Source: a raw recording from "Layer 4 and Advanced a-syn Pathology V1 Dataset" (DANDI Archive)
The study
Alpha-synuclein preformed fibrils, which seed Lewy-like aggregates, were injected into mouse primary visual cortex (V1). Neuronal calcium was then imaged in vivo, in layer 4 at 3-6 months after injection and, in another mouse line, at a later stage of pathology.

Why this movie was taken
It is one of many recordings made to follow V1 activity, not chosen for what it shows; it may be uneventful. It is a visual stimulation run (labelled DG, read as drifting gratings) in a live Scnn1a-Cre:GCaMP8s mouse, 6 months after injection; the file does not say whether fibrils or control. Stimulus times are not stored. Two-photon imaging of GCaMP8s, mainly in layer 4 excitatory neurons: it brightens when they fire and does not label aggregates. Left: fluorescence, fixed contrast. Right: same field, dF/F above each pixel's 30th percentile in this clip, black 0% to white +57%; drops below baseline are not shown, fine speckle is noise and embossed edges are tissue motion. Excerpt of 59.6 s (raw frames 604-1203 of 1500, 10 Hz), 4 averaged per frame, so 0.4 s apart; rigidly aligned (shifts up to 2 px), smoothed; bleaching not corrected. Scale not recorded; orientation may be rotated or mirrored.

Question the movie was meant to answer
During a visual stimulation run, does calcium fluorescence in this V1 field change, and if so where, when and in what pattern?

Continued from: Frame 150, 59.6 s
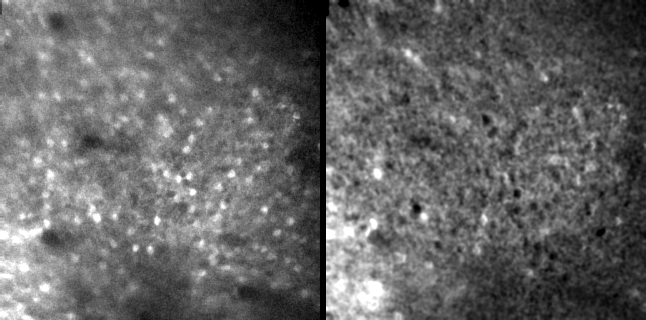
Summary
Layer 4 excitatory neurons in V1 receive thalamic and local recurrent excitation. When they fire, calcium enters, GCaMP8s brightens, and the signal fades as calcium is cleared. Over 59.6 s this population stayed sparsely active, with small, changing sets of cells firing for roughly one to a few seconds. Broader episodes interrupted this: scattered somata lit up together over raised neuropil at 15.2, 19.2, 22.4-24.8, 33.2-35.6 and 57.2 s, probably because shared excitation reached selected cells. Deep lulls followed or intervened at 17.6-18.4, 30.0, 42.0, 54.0 and 55.6 s, lowest at 42.0 and 54.0 s. Some neurons departed from the shared signal: a lower-right cluster built up from 19.2 to 20.0 s as neuropil fell, an upper-middle pair outlasted the collapse at 33.6 s, a central cell fired twice around 44.4 and 45.6 s, a lower-middle cell dominated at 50.8 s, and a left-side cell stayed bright from 57.2 to 59.6 s. Tissue motion is evident mainly at 15.2, 33.2-36.4 and 57.2-59.6 s, and it makes the late rise in the lower-left corner doubtful.

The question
The movie answers the question partly. Calcium fluorescence clearly changes: isolated somata rise and fall across the field, in shifting subsets rather than as one fixed group. The firm evidence is in single cells, such as the lower-middle neuron at 50.8 s, which is bright in both panels, and the central neuron at 16.0 s, which outlasts the neuropil. Co-active sets at 15.2, 19.2 and 57.2 s suggest shared drive. Field-wide and left-sided swings of roughly 10-20% are less certain in origin: cell bodies stay in register during several of them, as at 14.4, 27.6 and 54.8 s, which argues against large displacement, but small focus or light changes cannot be excluded. The recurrent dark spot left of centre is a neuron near its own baseline amid brighter neuropil, not evidence of motion. Field-wide swings of similar kind, somewhat smaller, occur in a spontaneous run from another mouse of this dataset, so they do not by themselves indicate gratings. Without stimulus times, the movie cannot show whether gratings caused any event, and without the treatment it says nothing about pathology.

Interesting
First, neuropil and somata often separate: diffuse signal rose at 14.4 s with few active cells, while a lower-right neuron switched on at 18.0 s in a lull. Shared, mostly subthreshold or axonal activity may differ from spiking output; in layer 2/3 of mouse V1, neuropil is likewise far more correlated across the field than cells are (PMC5519560). Confidence is low to moderate; a calcium-insensitive red marker, with pupil and running records, would separate focus shifts from arousal.

Second, close neighbours sometimes fire together or in sequence, as in the lower-right cluster at 19.2-20.0 s, whose members brightened again at 22.0-23.6 s, and the left-edge pair at 38.8-40.0 s. They may share inputs or tuning. Confidence is low from so few events; motion-corrected traces across the full run, shuffled-time controls and tuning to timed gratings would test it.

Third, a thin process brightened with the same right-of-centre soma twice, at 38.8 and 49.6 s, and each time faded before the soma, by 39.6 and 50.4 s. It may be a dendrite invaded by back-propagating spikes. Confidence is moderate that it belongs to this cell and low on mechanism; faster, higher-zoom imaging with a structural label could confirm continuity and compare decay.

